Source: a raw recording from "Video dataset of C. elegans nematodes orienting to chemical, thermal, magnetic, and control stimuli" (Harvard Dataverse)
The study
The authors filmed groups of wild-type C. elegans on agar to compare their behavioural strategies in chemical, thermal, magnetic or control conditions, using machine vision to obtain animal centroids.

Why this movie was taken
It is one of many repeat assays, a control for magnetotaxis in which coils cancel the Earth's magnetic field in the arena. Nominally 20-30 day-1 adult N2 worms start together in a droplet at the centre of a 10 cm square of agar and can crawl away only once it is absorbed (time not recorded). USB microscope, single greyscale view, no fluorescent marker or track overlay; worms are small bright curves. Only the central ~36 mm is seen, roughly 56 µm/pixel (inferred). 360 frames, 5 s apart, 0 to 29 min 55 s (inferred, no timestamps). Assays were randomly rotated. Background subtraction and dimming also fade worms that stay put and leave dark halos around clumps. Worms merge when clumped and may leave or re-enter the view; body undulations are not resolved. Fixed scratches, the dark spot and the cross are taken to be plate features, reflections or pen marks of unknown meaning.

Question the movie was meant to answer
With the magnetic field cancelled, when and how do the worms move from the centre, and do their paths share any direction?

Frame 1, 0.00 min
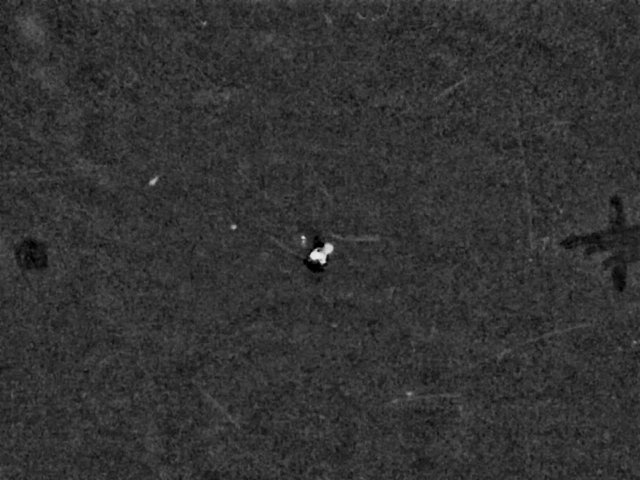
The system is a group of day-1 adult hermaphrodites, each about 1 mm long, on open agar. A worm crawls by passing dorsoventral bends along its body: motor neurons contract the body-wall muscle on one side while relaxing the other, and the surface water film presses the animal against the agar for grip. In other studies, worms taken off food first search locally, with frequent reversals and sharp omega turns, then suppress these turns and travel farther over tens of minutes. Sensory neurons bias this turning along chemical or thermal gradients; the AFD neurons have also been implicated in magnetic orientation, though that claim is disputed. Here the Earth's field is cancelled, so the test is whether dispersal loses any common heading. A shared direction would point to another cue or to chance.

At the start, nearly all the worms are probably still together in or beside the release droplet: one compact bright mass about 1.5 mm across sits at the centre, and individuals cannot be counted. Its smooth, rounded lobe could be remaining liquid, whose surface tension would hold worms in. A small spot beside the mass and two farther off may be early leavers or debris; only movement will tell. No dispersal direction can be read yet.

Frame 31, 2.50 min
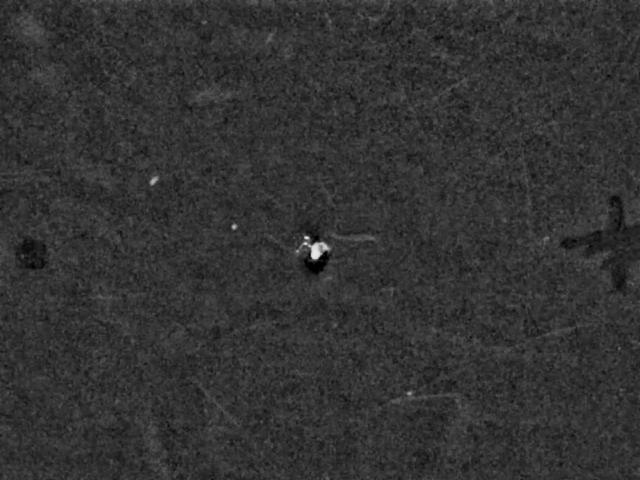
The worms are active but still held together at the release site. The bright mass changes outline from one moment to the next, its rounded lobe giving way to a different bulge, yet it stays in place. Worms probably keep bending and sliding over one another inside a residual liquid film. In liquid they swim with faster, longer-wavelength bends, and capillary forces at the edge resist escape; shifting glare or a shrinking droplet could also reshape the mass.

By 2.50 min a thin, curved strand just under 1 mm long, about one adult's length, reaches out from the edge, so one worm may be pushing onto the agar. The spot beside it brightens and fades without leaving, so it could be part of a worm or a wet-edge reflection.

The two distant spots have not moved, making debris or inactive worms likelier than early leavers. No worm has clearly crawled away, and one strand gives no heading to compare.

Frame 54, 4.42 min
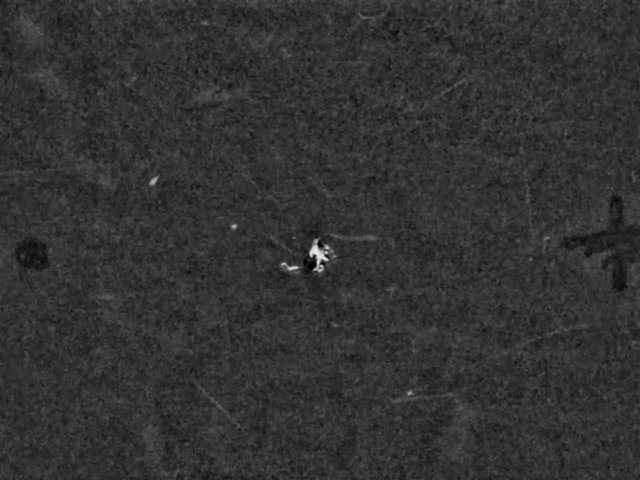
A first worm is breaking free of the group: one animal, or two in contact, now lies on open agar just clear of the clump. This bent body, about 1 mm long, was absent at 4.08 min and present at 4.42 min. Covering roughly a millimetre or more in that time fits ordinary crawling, so its muscle-driven waves now seem to be gaining grip on the agar.

Earlier attempts did not last. The strand at 2.50 min and the spot beside it were gone by 2.83 min, so that worm probably slid back into the clump, if it was a worm. After a compact phase near 3.2 min, projections appeared on other sides. The smooth lobe has now given way to separate prongs and a small loop, probably worm bodies, one perhaps coiled in a turn. The agar has perhaps absorbed enough liquid to weaken its capillary hold, although the liquid itself is not visible.

Most worms remain clumped, and a single departure cannot show a shared heading.

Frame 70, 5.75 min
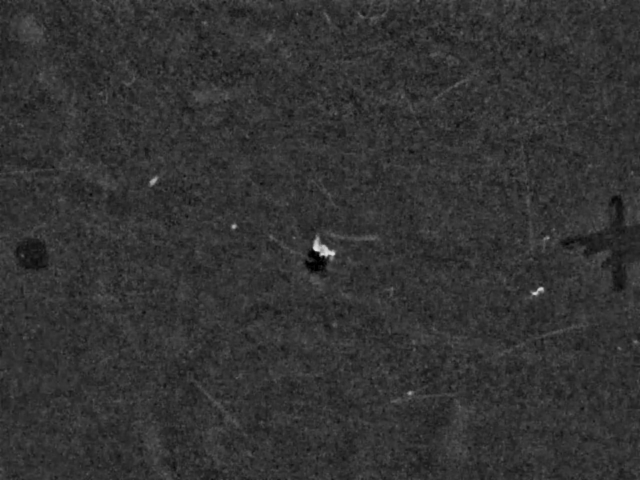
One worm has now left for good, while the rest stay bunched at the release site. It backs along the clump's edge from 4.42 min, rounds it to the opposite side by 4.83 min, then runs outward toward the cross, ending about 12 mm away. Its speed, roughly 0.22 mm/s for most of the run, is brisk for crawling, and its changing bends fit body waves with good grip on the agar. The run ends at 5.67 min, about 13 mm out; in the next five seconds the worm comes back by nearly a millimetre, probably a reversal, the usual first step of a change of course.

The prongs and loop seen at the clump are gone by 5.08 min, leaving a compact mass. Residual water probably still pulls bodies together, since N2 worms are weakly social (their high-activity NPR-1 receptor suppresses aggregation). Clumping may also hide worms that are simply inactive. Having begun on the opposite side of the clump, this lone run says nothing about a shared heading.

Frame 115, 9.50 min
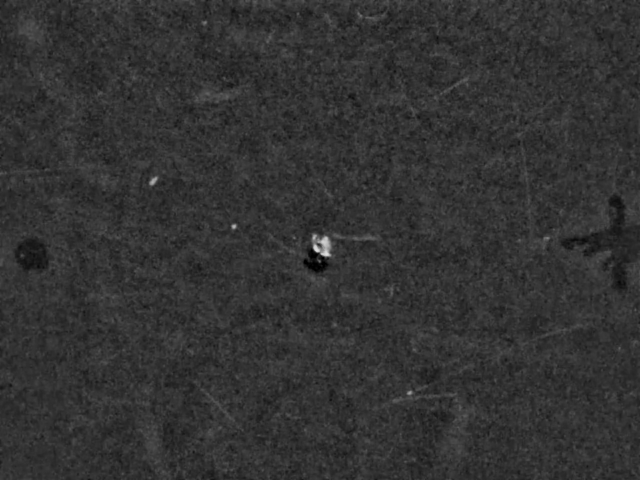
The lone worm reorients and probably crawls out of view, leaving the rest confined to the release site. It first backs up by more than 1 mm and lingers almost in place until about 6.08 min, then sets off on a new course roughly 40° from its outward run. Once moving it makes about 0.26 mm/s, as fast as before, so the reversal and pause, not slower crawling, cost it ground. It is last seen near the arm of the cross at 6.50 min, within a millimetre of the view's edge. Run, reversal and new run are the units from which worms build a search.

No other worm clearly leaves through 9.50 min, yet the clump keeps changing shape: prongs come and go, and gaps open between what are probably looped bodies. At least some worms are therefore active, so immobility alone cannot explain the delay. A thin water film probably still binds them, though mutual contact may contribute. The distant spots remain fixed, strengthening the case for debris. One turning path gives no evidence of a shared heading.

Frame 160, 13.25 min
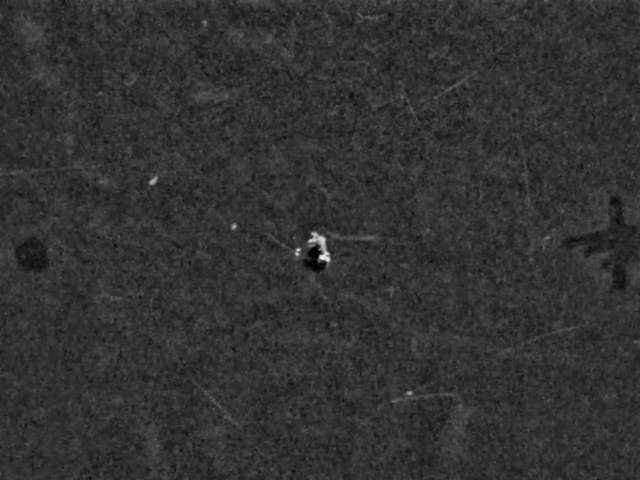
A second departure has begun, but this worm, or small group, lingers beside the clump instead of running outward. Around 11.25 min a body reaches out across the dark patch, by 11.33 min it shows on the side facing away from the cross, and by 12.00 min it stands clear on the agar. It then works around the clump's edge, still only about 1 mm from its centre at 13.25 min. Net speed is under 0.03 mm/s, roughly a tenth of the first worm's run, so reversals and turns probably cancel most forward progress, as in local search. Residual wetness could also hold it back. Its two bright parts could be one bent body or two worms.

The clump stays compact until about 12.00 min, then sends out projections and stretches into an arc about 2 mm long. Its worms are probably sliding apart as liquid is absorbed, though earlier openings closed again. Inactive worms could still be hidden in the clump; the dark patch beside it has kept its place since the start and is probably a plate mark.

The new exit is opposite the first worm's run, offering no hint of a common heading.

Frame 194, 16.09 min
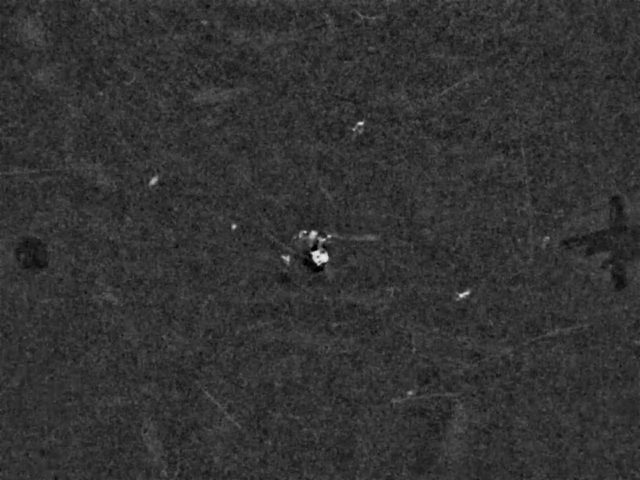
The clump is now losing worms more quickly: two probably pulled free between 14.17 and 14.67 min, after bodies projected from opposite edges. Near-simultaneous exits suggest a shared constraint is easing, probably the thinning water film, though worms stimulating each other by contact could also contribute.

One crawls to about 8.5 mm from the release site at roughly 0.09 mm/s, except near 15.59 min, when it shortens into a compact shape and gains little ground, probably in a turn or pause. The other, faint at first, curves outward at about 0.1 mm/s, then swings back sharply after 15.59 min. Such turns fit the local search expected after food removal.

The earlier lingerer appears still to be there, now bent and nearly 2 mm out. Remaining bodies separate along one edge, while a dense mass stays behind.

The two new worms' net displacements differ by roughly 90°. Both lie on the cross-facing half, like the first run, but three turning paths cannot establish a common heading.

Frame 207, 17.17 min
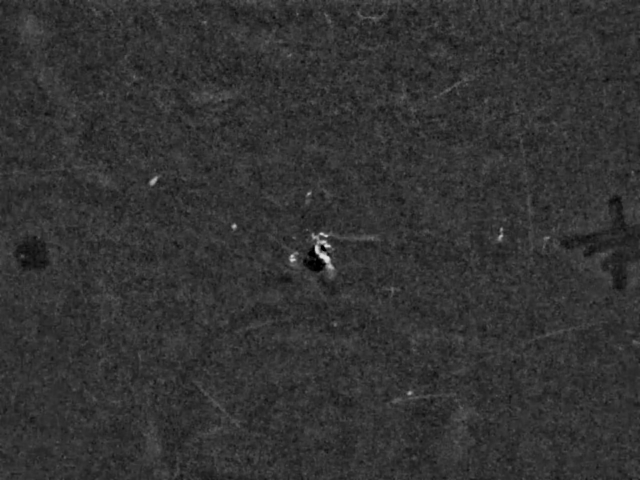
The two recent leavers are now steering independently, one veering onto a new course and the other doubling back. The worm nearer the cross crosses its earlier outward line at about 0.1 mm/s until 16.67 min, then slows and gains little ground, about 10 mm from the release site. The other advances until about 16.42 min, then heads back at roughly 0.16 mm/s, ending within about 3.5 mm of the release site. A reversal with a sharp reorienting turn probably explains this, though head and tail cannot be resolved and the worm is faint at 16.84 min. Returning suits local search; attraction to the group is possible but unproven.

The dense mass loosens into a jagged chain over 2 mm long beside the fixed dark patch, with single bodies separating along one edge. Yet none clearly leaves, so the faster exodus has not continued. The lingerer remains beside them, tightly bent.

Over this interval the two travellers' net displacements are nearly opposite, offering no sign of a shared heading.

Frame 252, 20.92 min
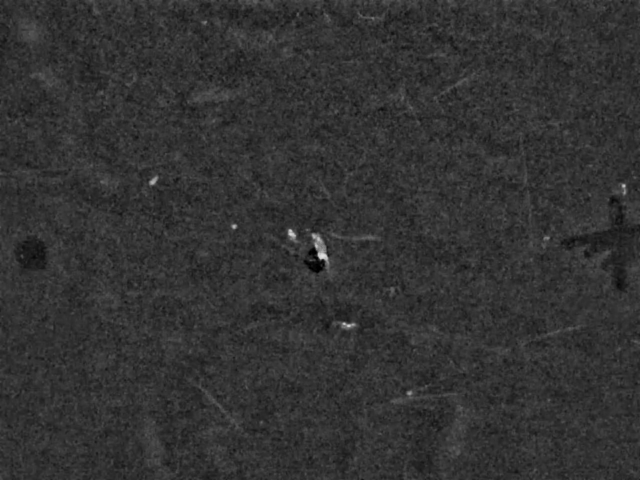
The group regathers, then sheds worms again, and at least one of them crawls straight back. The returning worm reaches the clump's edge by about 17.50 min, just after the lingerer touches it, and by 17.67 min nothing remains outside as the chain contracts into a compact mass; both have very probably rejoined. Residual moisture or contact may hold worms there, and attraction could draw them.

Between 19.08 and 19.50 min, two bodies come off the side away from the cross and move round to a side roughly perpendicular to it; they could be fresh leavers or the rejoined worms. They meet and overlap near 20.00-20.17 min, then part. One carries on to nearly 6 mm, turns, and is about 4 mm out at 20.92 min. The other shrinks to about 0.5 mm across at 20.34 min, probably coiled in a turn, then heads back and has merged with the clump by about 20.75 min. Another body, perhaps the same worm, then lies beside the clump on the opposite side.

The distant traveller pauses, then swings past the cross to about 17.5 mm, mostly at 0.045-0.07 mm/s, slowing again at the end. Local turning and wider travel thus coexist, with exits still lacking a shared heading.

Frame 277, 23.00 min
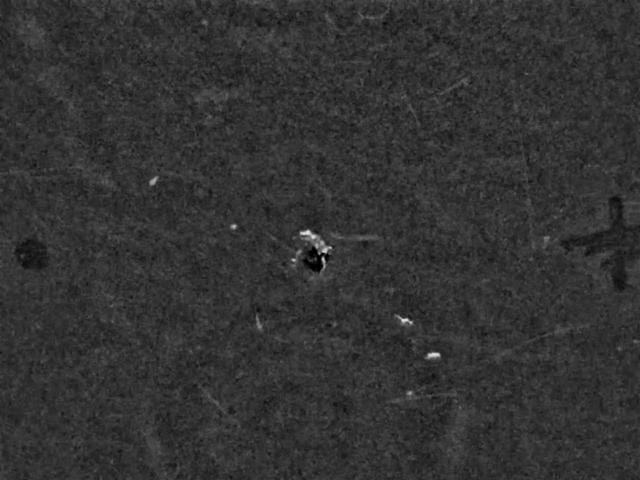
The group sheds two more worms, which separate from one edge of the clump by 21.59 min, so whatever holds the rest, probably residual moisture and mutual contact, is still letting go unevenly. Assuming they keep their order, one accelerates from about 0.1 to 0.15 mm/s, then slows; the other lags at about 0.05 mm/s and turns before speeding up again. They end about 9 and 6 mm out on similar bearings. That could reflect their common exit point, a shared cue or chance.

The worm already outside loops: it heads out at about 0.16 mm/s, turns sharply, comes partway back by 22.34 min, then veers away from the cross, ending roughly 90° from the other two. Such reorientations fit local search. The distant traveller dawdles for about a minute, then probably crawls out of view after 22.67 min.

The body beside the clump seems to rejoin by 21.25 min. By 23.00 min thin bodies extend around the dark patch, suggesting further loosening. Three exits on one side remain too few, and possibly too interdependent, to establish a heading.

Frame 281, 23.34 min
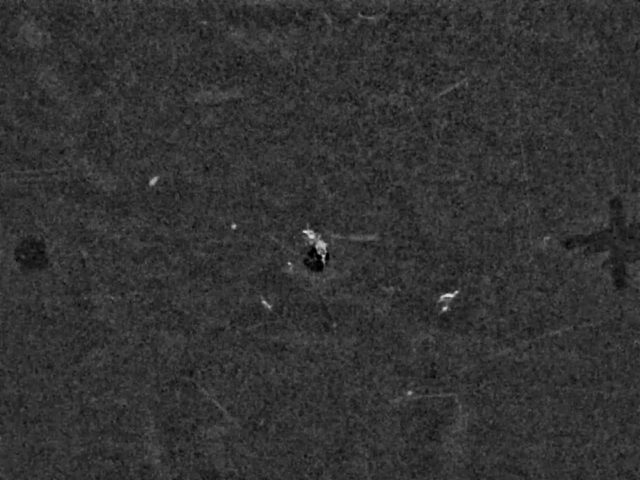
The two recent leavers converge because both change course at almost the same moment. Just after 23.00 min, still about 2.5 mm apart, the worm farther out swings round by roughly 110°, probably through a brief reversal or sharp turn, and its neighbour veers about 60° toward the same side. They then crawl nearly parallel, each at roughly 0.14 mm/s, and by 23.34 min their gap has shrunk to under 1 mm, with possible contact. Touch cannot have started these turns, since the bodies were more than a body length apart. Chance during local search is enough to explain them; a shared disturbance, attraction to secreted pheromones or another cue remains speculative. Their similar courses therefore last only seconds and are not clean evidence of a common heading.

The third traveller also turns about then: it crawls partway back toward the group, shortens at 23.17 min, probably while bending into a turn, then gains little ground, about 4 mm from the release site.

At the clump, a small body, probably another worm, now stands clear beside the dark patch. The others draw together along one edge, so departure and regrouping still coexist.

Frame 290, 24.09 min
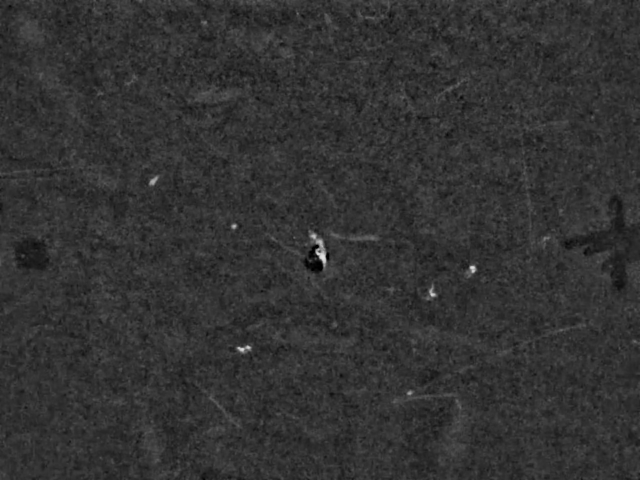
The two converging worms separate again, so their meeting produces no lasting association, as expected for a chance encounter between weakly social N2 animals. They stay close, veering together for about 15 s, and possibly touch. After 23.67 min one heads back toward the group at roughly 0.1 mm/s, then bends sharply away near 24.00 min. The other gains little ground, probably turning or pausing. By 24.09 min they are about 2.5 mm apart, though contact makes it uncertain which is which. Touch might have triggered the reorientation, but spontaneous turning in local search would look the same.

The third traveller lingers until 23.67 min, then runs outward at about 0.15 mm/s and curves away, ending nearly 7 mm from the release site. No common heading emerges.

The small body beside the dark patch is an active worm: it rounds the patch at roughly 0.08 mm/s, then is gone by 24.00 min. It probably rejoined the clump, whose bright edge has lengthened on that side, though fading is possible.

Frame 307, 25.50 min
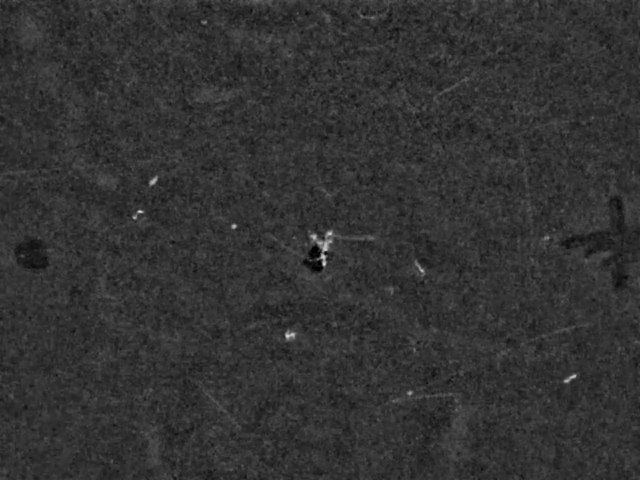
Two worms now make sustained runs while a third lingers, so individuals released together may be in different search states, although random timing of turns could look the same (PMC12310198). The former third traveller sweeps around the side away from the cross at about 0.11-0.16 mm/s, then slows after 25.25 min, about 10 mm from the release site. The pair member nearer the cross runs toward it at up to 0.18 mm/s, then curves roughly perpendicular, ending nearly 16 mm out. Without obvious reversals, these paths resemble the turn-suppressed travel expected later off food, though a minute of running cannot prove a switch. The other pair member drifts partway back toward the group and stalls near 6 mm, still turning.

A fresh leaver separates by 24.84 min, moves at about 0.14 mm/s, then slows into a compact shape, probably a turn, nearly 5 mm out. The clump opens into a branched chain by 25.50 min, suggesting weaker cohesion as residual water is lost.

The two runners' late courses diverge by about 130°, arguing against a common heading.

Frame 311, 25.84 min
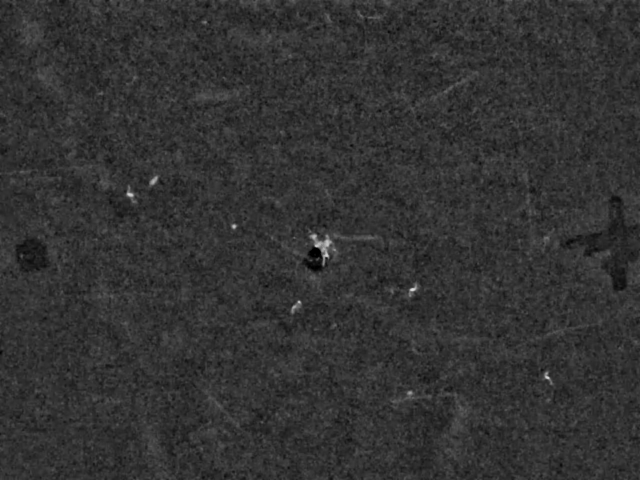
The travelling worms have slipped back into turning, which weakens my earlier suggestion that two were settling into turn-suppressed travel. The runner nearer the cross now makes slow net progress back inward, by about 1 mm, then bends sharply by 25.84 min. The one on the opposite side slows to about 0.06 mm/s and veers onto a new line roughly 11 mm out. Both could be brief reorientations within longer runs.

The fresh leaver's compact posture at 25.50 min probably was a turn: it unfolds and heads back at about 0.11 mm/s, then stalls near 3.5 mm. The lingerer also shortens and hooks before crawling off sideways, neither nearing nor leaving the group. That sequence fits an omega turn, though the bend itself is not resolved.

The clump's branches draw together and none clearly leaves, so its loosening remains reversible. Two travellers move in similar directions, a third oppositely and the fourth across them, giving no common heading.

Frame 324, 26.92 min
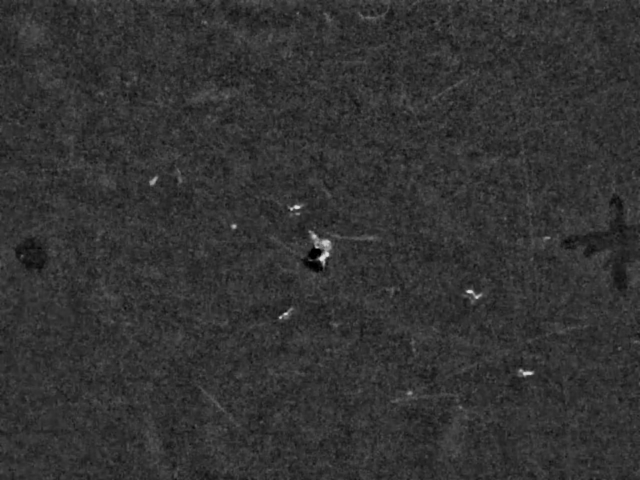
The group releases another worm while those already outside mostly turn in place, so the emerging pattern remains intermittent exit followed by local search. A projection extends from the clump at 26.59 min. By 26.75 min a body, either one bent worm or two together, stands clear, and it ends about 2.5 mm out, roughly 120° around the release site from the stalled fresh leaver. The clump keeps a rounded mass and a prong, so most worms probably remain bound.

The lingerer appears to back up, then swings onto a new line toward the cross, speeding to about 0.14 mm/s by 26.92 min; a reversal followed by a turn fits. The runner nearer the cross stalls from 26.00 to 26.59 min, shortens, then heads inward at up to 0.1 mm/s. The opposite runner advances at about 0.13 mm/s, doubles back after 26.34 min and nets inward, prolonging its turning phase. The fresh leaver alternately shortens and extends with almost no progress.

Final courses of the two worms on the cross side are nearly opposite, so no common heading appears.

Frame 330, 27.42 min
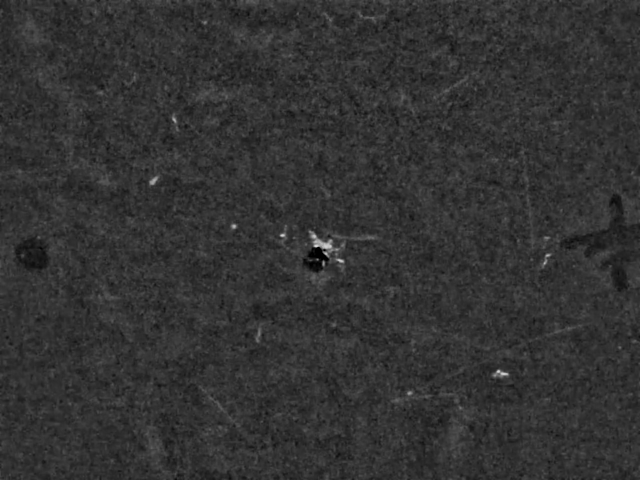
The group is loosening again while most worms outside steer onto new courses. From 27.00 min slender bodies push out side by side from the clump's cross-facing edge, and by 27.42 min one appears almost free. Weakening capillary hold as the film thins could explain several emerging together, though contact between worms might rouse neighbours, and earlier loosening reversed.

The lingerer has become a runner: it crosses toward the cross at about 0.15-0.2 mm/s, then curves nearly perpendicular after 27.25 min without obvious stopping. The opposite runner backtracks briefly, then resumes outward at about 0.14 mm/s, so its turning phase was temporary. The fresh leaver moves sideways, shortens at 27.25 min and veers outward, consistent with an omega turn. The newest leaver arcs beside the clump, then swings back, while the worm nearest the cross earlier creeps inward.

The two runners' final courses lie within about 50° of each other, but the fresh leaver heads the opposite way and the others across them, so no common heading appears.

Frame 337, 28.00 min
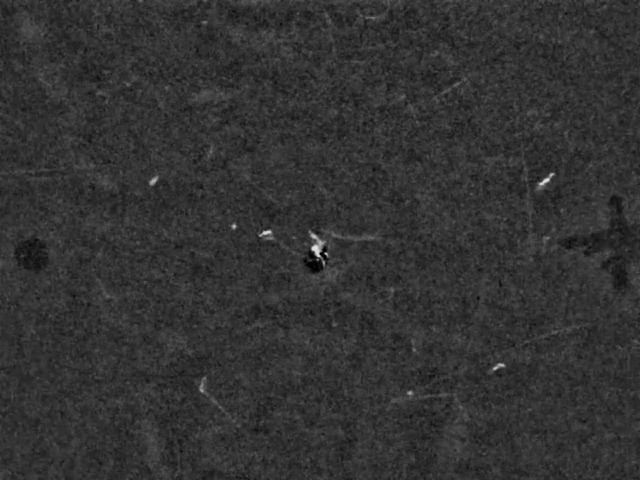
The clump again seems to hold on to worms that had nearly escaped. The body that was almost free curls into a loose loop at 27.50 min and stands clear on the agar by 27.67 min. It skirts the edge until 27.83 min, is only a smear at 27.92 min and cannot be made out at 28.00 min, so it has either slid back in or faded. A projection beside it also withdraws. Residual moisture or contact probably still outweighs brief traction, so the latest loosening has released no lasting traveller.

Outside, runs and reversals continue side by side. The former lingerer keeps running past the cross at about 0.12 mm/s, and the fresh leaver runs outward at a similar speed to about 10 mm, both without obvious stops. The worm creeping inward on the cross side backtracks almost along its own line after 27.67 min, as in a long reversal. The opposite runner turns back from 11 to about 8 mm, so its outward run was brief, and looks faint at 28.00 min. The newest leaver approaches the clump, then retreats to about 3 mm.

The two steady runners diverge strongly, so no common heading appears.

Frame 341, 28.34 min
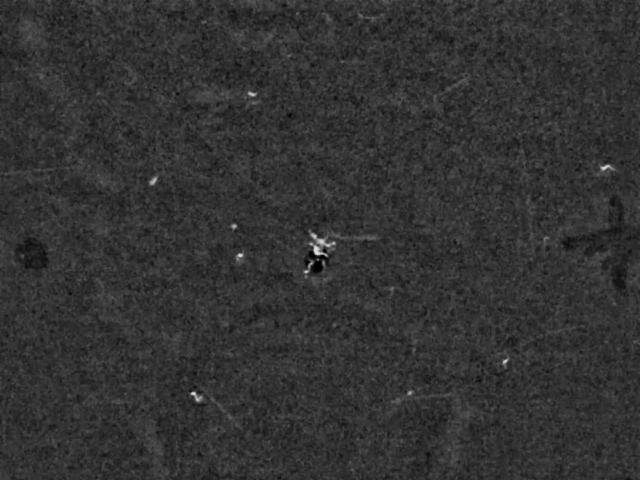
The clump loosens again while the worms outside split between running and turning. By 28.34 min, slender bodies project from several sides, and one reaches across the dark patch to its edge away from the cross. Worms are probably pushing through a weakening water film in different directions. A small body is clear beside the cross-facing edge at 28.08-28.25 min, probably the worm that faded there earlier; by 28.34 min it is no longer separate, so none clearly leaves.

Two worms run. The former lingerer holds roughly 0.18 mm/s, ending about 17 mm out and near the view's edge. The opposite runner, faint for a few frames, breaks off its return and swings by more than 70° onto a new line, at nearly 0.2 mm/s, to about 9.5 mm. Returning toward the group was thus one leg of a turning path. The fresh leaver slows and shortens after 28.17 min, ending its run. The cross-side backtracker bends repeatedly with little net gain, as if its reversal has led into a turn. The newest leaver resumes outward at about 0.1 mm/s, to just over 4 mm.

The moving worms head toward the cross side, away from it and across both, giving no common heading.

